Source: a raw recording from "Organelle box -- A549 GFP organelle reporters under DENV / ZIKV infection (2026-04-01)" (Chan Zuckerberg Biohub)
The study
Live A549 human lung adenocarcinoma cells, each well carrying one GFP-tagged organelle marker (SEC61B, TOMM20, EEA1 or CLTA), were imaged in 3D every 6 hours on a spinning-disk confocal, either uninfected or with Dengue or Zika virus, in two replicate wells each.

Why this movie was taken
It is one field of an uninfected control well (C1), one of 16 uninfected fields with this marker, collected for comparison with 17 Dengue and 17 Zika fields. It was not chosen for what it shows and may be uneventful. Left panel: GFP-tagged EEA1, a marker for early endosomes, in grey; a maximum projection that may not span the cells' whole depth, reduced in size, gamma 0.7, brightest parts can saturate. Right panel: label-free phase of the same field, one plane, reconstructed from brightfield. No nuclear or membrane channel is shown. Scale 0.352 µm per pixel. Only 4 frames, at 0, 6, 12 and 18 h after the first frame, so cells can move, divide or detach unseen between frames. Contrast is fixed across movies; bleaching, drift and focus are not corrected. Fields of one well may overlap and are not independent replicates.

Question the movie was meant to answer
What do the EEA1 signal and the cells' number, shape and arrangement look like over 18 h without virus, and does any of it change?

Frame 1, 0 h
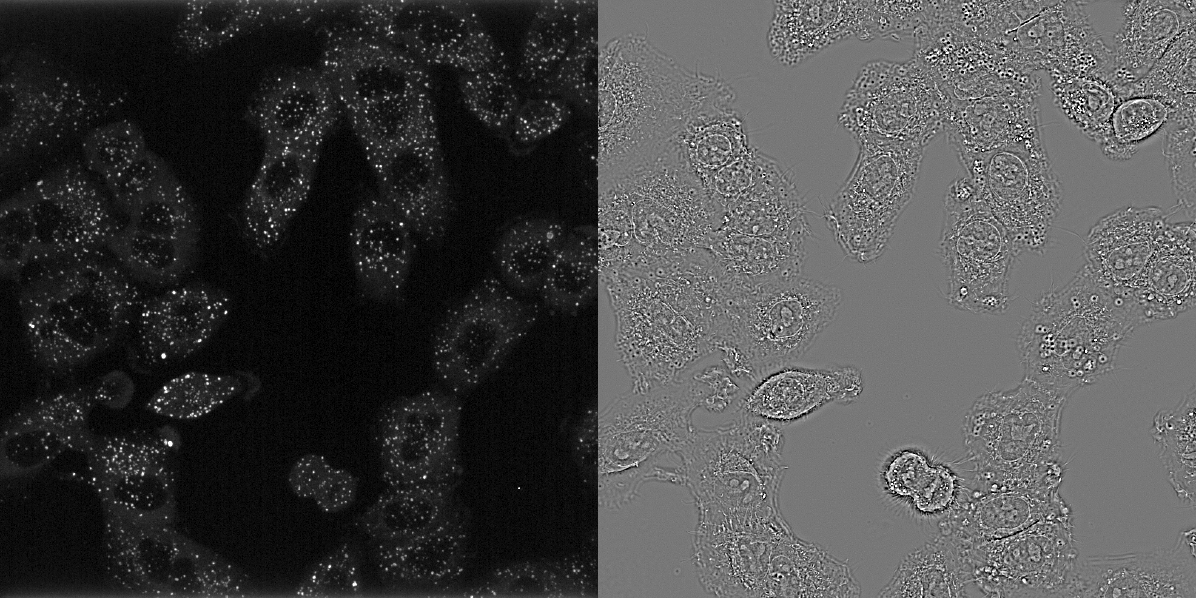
These A549 lung carcinoma cells are internalising membrane and cargo through early endosomes. EEA1 is a long tether that docks on endosomes carrying Rab5-GTP and PI3P and helps incoming vesicles fuse with them, so each punctum reports an early endosome or a small cluster, and the faint haze is probably the unbound cytosolic pool. Dengue and Zika are known from other work to enter largely by endocytosis and to fuse from acidified endosomes. This virus-free well sets the baseline for endosome number, size and placement, and for cell growth.

At the start, the cells form flat, spread islands with open substrate between them. Nearly every cell holds many separate endosomes scattered through the cytoplasm, while nuclei appear as dimmer areas; puncta over them probably lie above or below in the projection. Most endosomes are near the resolution limit, but one cell carries a larger ring, consistent with EEA1 coating the rim of an enlarged endosome. Haze and brightness vary between cells, probably through expression and thickness.

The culture is proliferating: one rounded, two-lobed pair looks like daughters in late cytokinesis, with endosomes in both halves. A compact, spindle-shaped cell has bright, crowded puncta, perhaps because it is thicker. Several cells also contain round phase vesicles of unknown identity, possibly lipid droplets or vacuoles.

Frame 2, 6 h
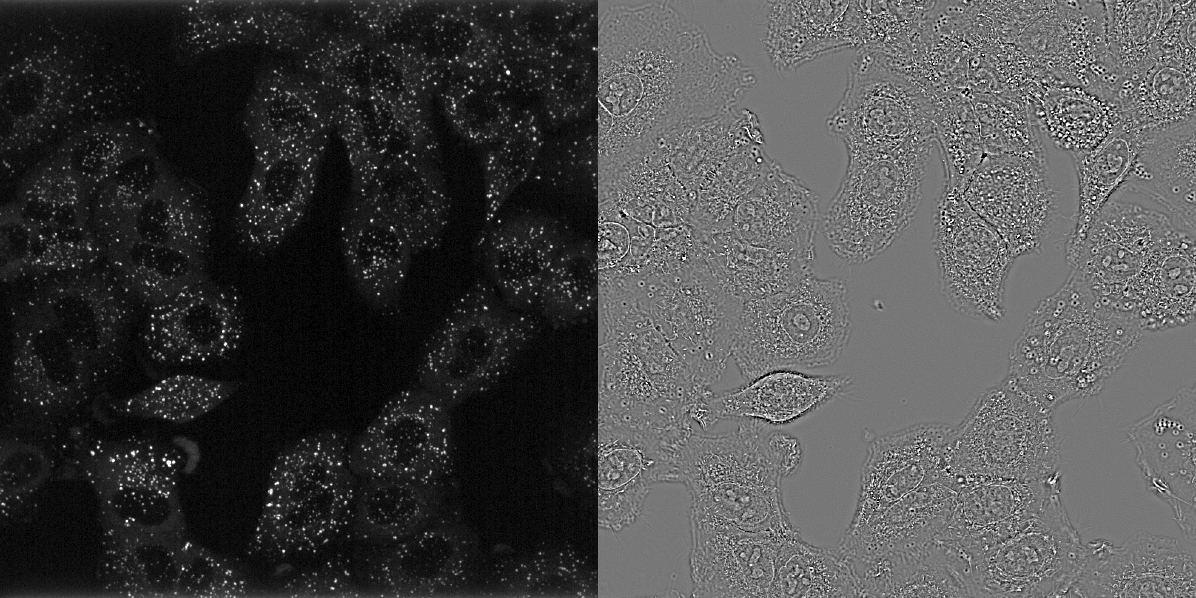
The rounded pair has left division and returned to interphase. In its place two flattened daughters, by position almost certainly the same cells, lie broadly attached beside their neighbours over about three times the pair's area. Their endosomes are about three times as numerous, and the brightest are brighter, some apparently enlarged or clustered. In other cells clathrin-mediated uptake stops in early mitosis and resumes in late anaphase (PMC3924242), so renewed supply and EEA1-supported fusion may contribute. Their summed EEA1 signal also roughly triples, however, so much of the rounded pair probably lay beyond the projected depth.

The islands are already growing together: spreading cells cut the open substrate from about a third of the field to a fifth. At the edge of the upper group, a compact cell has apparently flattened into a pointed shape that reaches the group below, with bright endosomes running into its tip. The spindle-shaped cell remains compact but has lost its blunt protrusion; a faint rim now beside its other end may be its own or a neighbour's ruffle, so reversed polarity is only a guess. Below it, a cell keeps its endosomes crowded beside the nucleus, probably where microtubules converge, with larger puncta at its upper edge. Its crescent-shaped protrusion carries brighter diffuse EEA1 than the cell body but almost no puncta, so it is probably a thick, cytosol-filled ruffle that endosomes do not enter.

Most cells keep scattered, separate endosomes, so the baseline shows no culture-wide clustering or loss.

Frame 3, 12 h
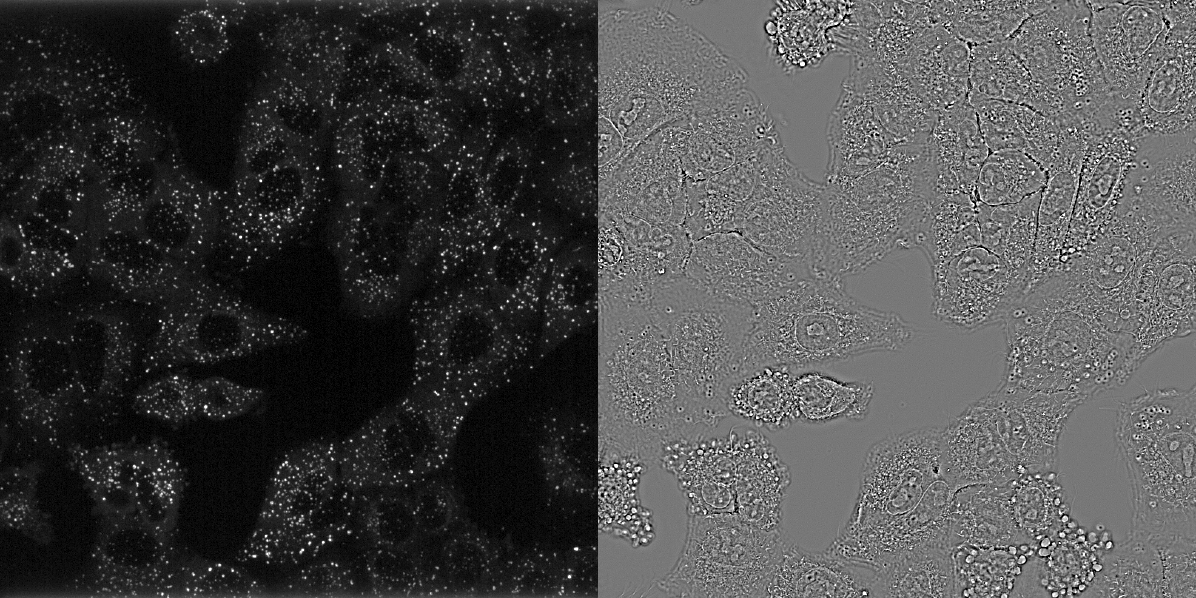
The epithelium keeps closing its gaps: cells spread and crawl until open substrate falls to about an eighth of the field. The two finger-like groups have merged with each other and now touch the islands on both sides. Several cell borders stand out in phase, which shows contact or narrow clefts but not junction maturity. A cell facing the gap has stretched from a rounded outline into a pointed protrusion with endosomes along it, unlike the earlier crescent, so cargo uptake and sorting could extend into this one.

Two cells have probably divided unseen. Where the spindle-shaped cell lay, two attached cells now each contain endosomes. The cell with crowded endosomes has given way to two side by side, each with its own smaller nucleus, separated by a sharp seam. The single perinuclear crowd is now two, still brighter than in most cells, as if the endosomes had been shared between daughters. Neighbours moving in cannot be excluded.

Both these daughters, one of the spindle-site pair, a rounded cell at the top and several cells at the lower edges have beaded margins. Faint diffuse EEA1 bulges into lobes around the crowded pair, which favours cytosol-filled surface blebs over internal vesicles. Their occurrence on fresh-looking pairs suggests respreading after mitosis for some, but stress or early death remains possible. Their EEA1 stays punctate, so endosomes persist. Most other cells keep the scattered baseline pattern.

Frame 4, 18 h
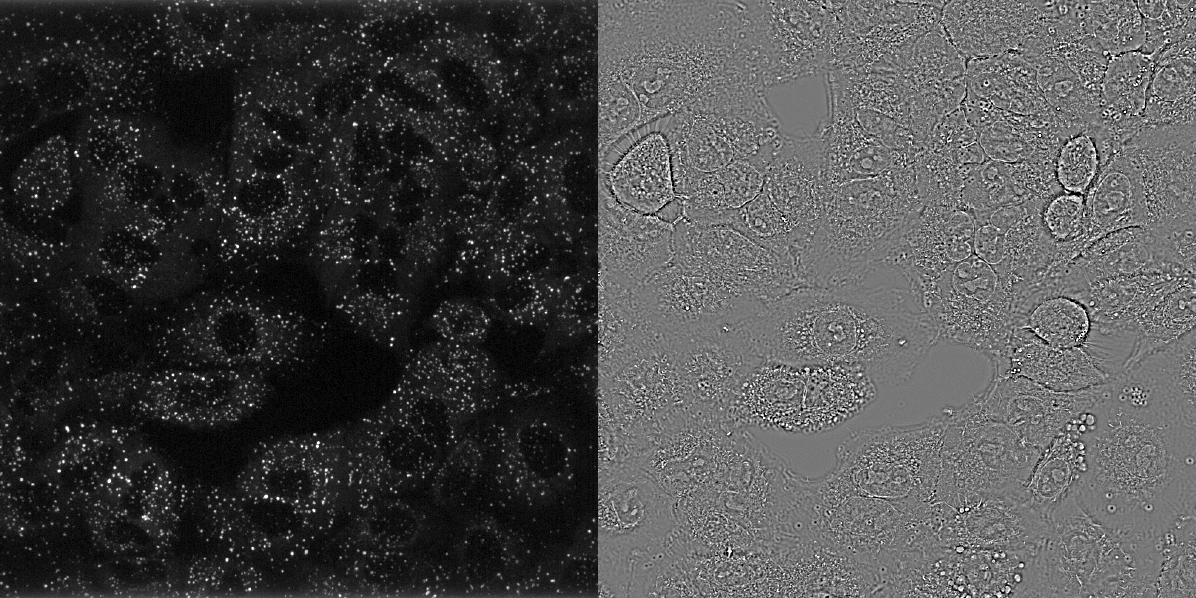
The epithelium has almost closed over the substrate, leaving about 4% of the field open: the right-hand gap is covered by spread cells, the upper one is a small pocket, and the central one is narrower. The cell that pointed into it has replaced its tip with a broad lamella that few endosomes enter; its diffuse EEA1 is barely above background, so it is probably too thin for them.

Several cells have rounded up inside the sheet. One, on the left, is joined to its surroundings by retraction fibres and shows no nucleus as a dim area in EEA1 or an outline in phase, as expected if the envelope has broken down in mitosis. Two lie side by side, perhaps daughters. Their smooth margins suit mitosis or recent division, but detachment is possible without a DNA marker. The rounded cells keep separate puncta.

The lower-left cells and the top rounded cell no longer show beaded margins; flat cells occupy those sites. The crowded cell's site still holds unusually bright puncta, which favours recovery of the same two cells over replacement. The pair at the former spindle-shaped cell's site has spread and stays joined at a seam, supporting division, but beads now ring both cells, where only one was clearly beaded before. Beads also persist at lower right, so beading is both resolving and appearing.

Without virus, crowding increased over 18 h, while early endosomes stayed scattered and discrete: puncta per covered area rose by about a fifth, with typical brightness unchanged.

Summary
A549 cells take up membrane and cargo into early endosomes, where EEA1 tethers incoming vesicles so they can fuse, while the cells also divide, crawl and spread into a sheet. At 0 h they form islands with about a third of the substrate open, and scattered EEA1 puncta over a faint, probably cytosolic haze. One rounded pair appears to be finishing division with endosomes in both halves; by 6 h two flattened cells with more, and some brighter, puncta occupy its place, and islands have begun to bridge. By 12 h most have joined, and a compact spindle-shaped cell and a cell with crowded endosomes have each apparently become two. Several cells, including three of these four, have beaded margins, consistent with blebbing. By 18 h only about 4% of the substrate is open, while several rounded cells suggest continuing division. Many beaded cells have given way to flat ones, favouring recovery, but the pair at the spindle-shaped cell's site is now beaded all round. Throughout, most endosomes remain separate and scattered around the nuclei.

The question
The movie answers this partly. Cell arrangement changes clearly: open substrate falls from about 32% to 21%, 13% and 4%, as islands start to bridge by 6 h and form a nearly continuous sheet at 18 h. Cell number probably rises, supported by the dividing pair (0 to 6 h) and by two sites where one cell became two (6 to 12 h), but migration across the field edges also adds cells and there is no nuclear marker. Shapes vary between flat, pointed, rounded and beaded. EEA1 stays punctate in all four frames, with brightness and clustering changing in individual cells but no culture-wide collapse or loss. Detected puncta per covered area rise by about a fifth and their typical brightness is steady. Three other uninfected fields also closed their gaps with steady puncta brightness, their densities rising by between a few per cent and about 40%. This may reflect crowding or thicker cells, because focus and projection depth are uncontrolled. One field cannot define the uninfected baseline.

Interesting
1. Some protrusions carry diffuse EEA1 but almost no puncta, whereas pointed protrusions at 6 and 12 h contain endosomes. Thickness may explain the thin lamella at 18 h, but not the crescent at 6 h, whose haze is brighter than its cell body's; lack of microtubules or dense actin in a ruffle may keep endosomes out. The contrast is clear, the cause a guess; faster 3D imaging with labelled microtubules and actin, plus nocodazole, would test it.

2. The presumed daughters at 6 h have about three times as many puncta as the rounded pair at 0 h, the brightest apparently larger or clustered. Area and summed signal also tripled, so flattening into the projected depth could explain the number; brighter puncta could reflect renewed uptake and fusion after mitosis. Confidence in a biological rebound is low; full-depth imaging every few minutes with a DNA marker and Rab5 would distinguish them.

3. Beaded margins appear on cells at both sites of apparent division by 12 h; one pair looks flat by 18 h while the other is beaded all round. Two other uninfected fields also contain beaded cells. This could be respreading after mitosis, reversible blebbing, or stress, and not every beaded cell is visibly paired. The beading is clear, its link to division moderately likely at best; frequent imaging with membrane, DNA and caspase reporters would decide, and matter before blaming a virus for similar beading.

